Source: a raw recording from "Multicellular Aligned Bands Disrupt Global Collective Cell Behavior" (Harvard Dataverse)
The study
The authors confine cells to small printed collagen islands on soft gels and study collective cell behavior over days in culture. Other experiments in the archive use shorter-interval time-lapse or calcium depletion.

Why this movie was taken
It is one of many untreated islands imaged about daily to follow whole islands over culture days 1-4; it was not chosen for what it shows. Cells are primary pig aortic valve interstitial cells (inferred; files are unlabelled) on a circular island nominally 400 µm across, on a polyacrylamide gel of about 20 kPa, in standard medium with 10% serum. Grey is 10x phase contrast, about 1 µm per pixel (inferred); there is no fluorescent marker. Four frames: 0, 27.5, 50.8 and 80.1 h, with day 1 about 24 h after seeding. Medium was changed every 48 h and a caspase dye (not shown) added before imaging. Single cells cannot be followed between frames. The island was relocated and cropped each day, so position, focus and contrast vary; black margins lie outside the camera field. Background was evened out and one fixed contrast applied.

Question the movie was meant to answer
Does the organization of cells on a confined island change over four days in culture, and if so, how and where?

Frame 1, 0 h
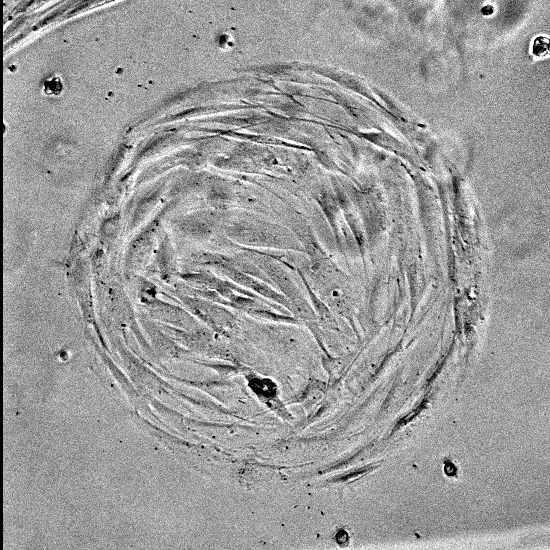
Valve interstitial cells, the contractile fibroblasts that maintain the aortic valve's matrix, are confined here to a disc of collagen. Integrins let them grip the collagen, while the bare polyacrylamide around it offers little to hold. In fibroblast-like cells generally, actomyosin stress fibres pull on these adhesions and on neighbouring cells, so a whole island can behave as one contractile sheet; on a gel of about 20 kPa, serum probably favours strong spreading and tension. Elongated cells also tend to align with neighbours and along boundaries. The experiment asks whether this collective order changes over four days as cells pull, move and perhaps divide.

About a day after seeding, the cells already cover the disc as a nearly continuous layer. Around most of the rim, long spindle cells lie parallel to the edge, forming a circumferential band several cells deep. A closed ring of alignment cannot continue smoothly to the centre, and the interior cells instead run obliquely in local bundles that meet the band at an angle, with broader, flatter cells between them. The left margin looks less orderly and more granular. A dark, compact body in the lower interior could be a dying cell or debris; phase contrast cannot distinguish them. Tension itself is not visible.

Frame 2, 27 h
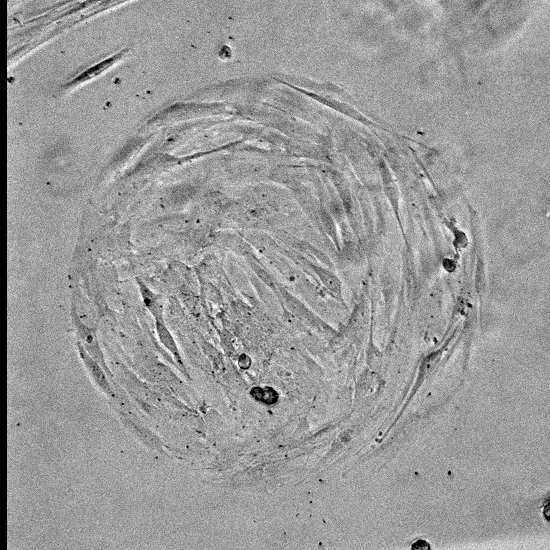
The sheet has kept its grip on the whole disc while its interior cells turn, so any contraction so far has not visibly pulled the margin inward. In the lower-left interior, the shallow oblique bundles have given way to broad, granular cells and steep, slender spindles whose direction is about 40° steeper than before. The upper-right interior bundle keeps its direction, so the cells reorient region by region rather than rotating as one disc. Long cells still follow the upper and right rim, but the band is sparser and less parallel to the edge, most of all along the lower-left margin. Interior cells probably slide past one another and remodel their adhesions, drawing rim cells out of line. Softer contrast may hide some of the band, but would not by itself turn the interior direction.

Rounded bodies now sit among the right-rim cells and in the lower interior. They could be detaching, dying or mitotic cells, but rounded bodies also lay on the gel around the island at 0 h, so some may simply have settled on the sheet. The dark compact body has not moved in over a day, which favours dead material over a dividing cell. A spindle cell now lies outside the island, toward its neighbour, so the bare gel is not wholly non-adhesive.

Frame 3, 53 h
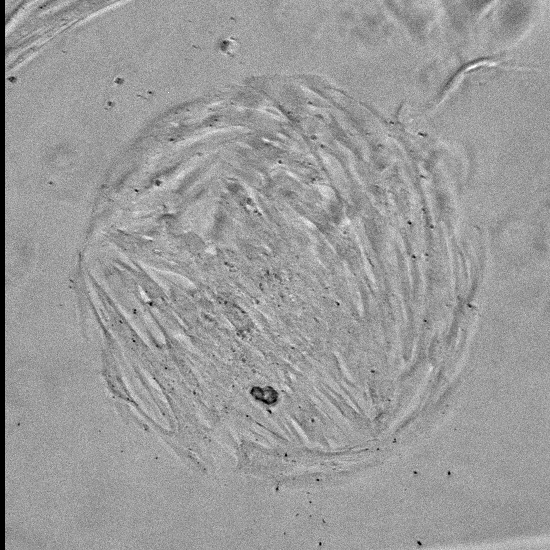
The interior cells now share one oblique direction across much of the island, extending the steeper direction that appeared at 27 h rather than restoring the shallow one of 0 h. The lower-left interior, broad and granular a day ago, holds slender cells lying obliquely, and this direction continues through the centre. Long cells line the right rim several deep, while those inside the upper-left rim bend into a chevron. Bundles converge at the left margin and at the lower-right rim, and there the cells no longer run parallel to the edge; overall the rim is no more circumferential than at 27 h. Spindle cells in other discs also concentrate misfit, at two defects [PMC8767198], because a ring along the edge cannot match a single direction inside. Crowding, contact guidance and shared tension probably drive the alignment; division may have added cells, but I cannot count them.

Part of the lower-left edge has straightened and moved inward by up to about 20 µm, leaving a faint outline outside. This suggests local contraction or detachment, while most of the margin holds. Two of three other untreated islands already have large gaps at their margins by this time, so partial release is plausible here.

The rounded bodies are gone, through detachment, medium exchange or respreading after mitosis. The dark body has not moved while cells reorganized around it, strengthening the case for debris.

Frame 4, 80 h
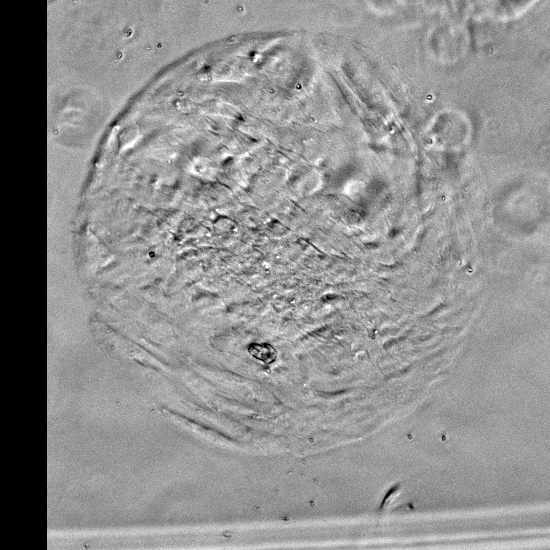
The sheet still covers nearly the whole disc, but its cells no longer show the broad oblique order of 53 h. Short, irregular ridges and granular patches fill the middle, with only a few thin oblique strands left, and the several-deep band along the right rim is hard to find. The break-up may be partly apparent: the image now has one-sided shading, as if lit obliquely, which can hide cells lying along the shading direction and emphasise those across it. The clearest long cells lie along the lower-left margin and in a bundle inside the upper-right rim. At the top, that bundle starts where the upper-left border ends, at a pale wedge. The upper-left chevron and both convergence sites have faded, so misfit probably shifted rather than staying fixed.

The sharp upper-left border and the pale lower-right one are probably two sides of the same shading on a continuous margin, so they do not show that cells there are tauter or piled up. The two largest blurred bodies over the upper interior sit where blurred patches already lay at 0 h, so they are more likely fixed objects out of the cell plane than newly rounded cells; some smaller ones could still be rounding or stacked cells. The upper-right bundle leaves a fainter outer zone, perhaps local inward pulling.

The lower-left edge has not retreated further: faint granular material now reaches about 10 µm farther out along part of it, so cells may have respread there, though a small pale notch remains.

The sheet therefore stays attached while its internal order shifts. The dark body stays put, as debris would.

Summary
Valve interstitial cells on this island are held by adhesion to collagen. In fibroblast-like cells generally, actomyosin pulls on those adhesions and on neighbours, while crowding and boundaries favour alignment; the movie shows cell arrangement, not these forces. At 0 h (about a day after seeding), a nearly continuous layer had a band of long cells parallel to most of the rim, with oblique bundles inside. By 27 h, the band was sparser and the lower-left interior cells, many now broad and granular, ran about 40° steeper, while the upper-right bundle kept its direction. By 53 h, slender cells shared one oblique direction across much of the island, with a chevron and two sites where bundles converged on the rim, and part of the lower-left edge had moved inward by up to about 20 µm. By 80 h, those patterns had faded and the centre looked irregular, though shading in that frame exaggerates or hides some of this. Throughout, most of the margin held. Probably the cells continually exchange positions and remodel adhesions within a stable boundary.

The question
The movie answers partly. Organization changes on this island, by region: a rim band with shallow oblique bundles at 0 h, a steeper interior and weaker band at 27 h, one broad oblique direction at 53 h, and no clear common direction at 80 h. The rim's circumferential order falls most between 0 and 27 h and is about the same at 53 h. The interior turn by 27 h and the shared direction at 53 h are the firmest changes. The 80 h result is much less certain: one-sided shading changes which cell directions are visible, so neither stronger rim alignment nor the full loss of oblique order can be claimed, and the two largest blurred bodies recur from 0 h at the same places. Islands also differ: of three other untreated islands, two had large marginal gaps by 51 h and had shrunk or largely detached by 80 h, while the third stayed attached, with a rim band and oblique strands inside. One island, sampled daily, cannot give a typical course, a mechanism or individual cell movements.

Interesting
1. Misfit sites form and fade: the chevron and convergence sites at 53 h are gone or faint by 80 h. They could be mobile orientation defects; in myoblast sheets most such defects move, and the few that stay still become places where cells pile into a second layer [PMC10019763]. Fairly sure they were present at 53 h, less sure of their loss, unsure of the cause. Test with hourly imaging, nuclear labels and orientation maps across many islands.

2. Part of the lower-left edge moves inward by 53 h while the rest holds, and by 80 h faint material reaches slightly farther out again. This could be tension-driven local detachment, later repaired; the wider gaps in two other islands may be the same process going further. Moderately sure of the retreat, less of the recovery. Test with traction microscopy, labelled collagen and adhesions, and low-dose myosin inhibition.

3. A spindle cell lies outside the island at 27 h; at 53 h a thin, curved object, a cell or a fibre, lies near the upper-right rim, and at 80 h a small curved one lies below. They may have escaped, or settled from medium and attached weakly; loss from islands could relieve crowding. Fairly sure of the 27 h cell, unsure of the others and of any origin. Test by labelling cells on separate islands and staining the gel for adsorbed matrix.

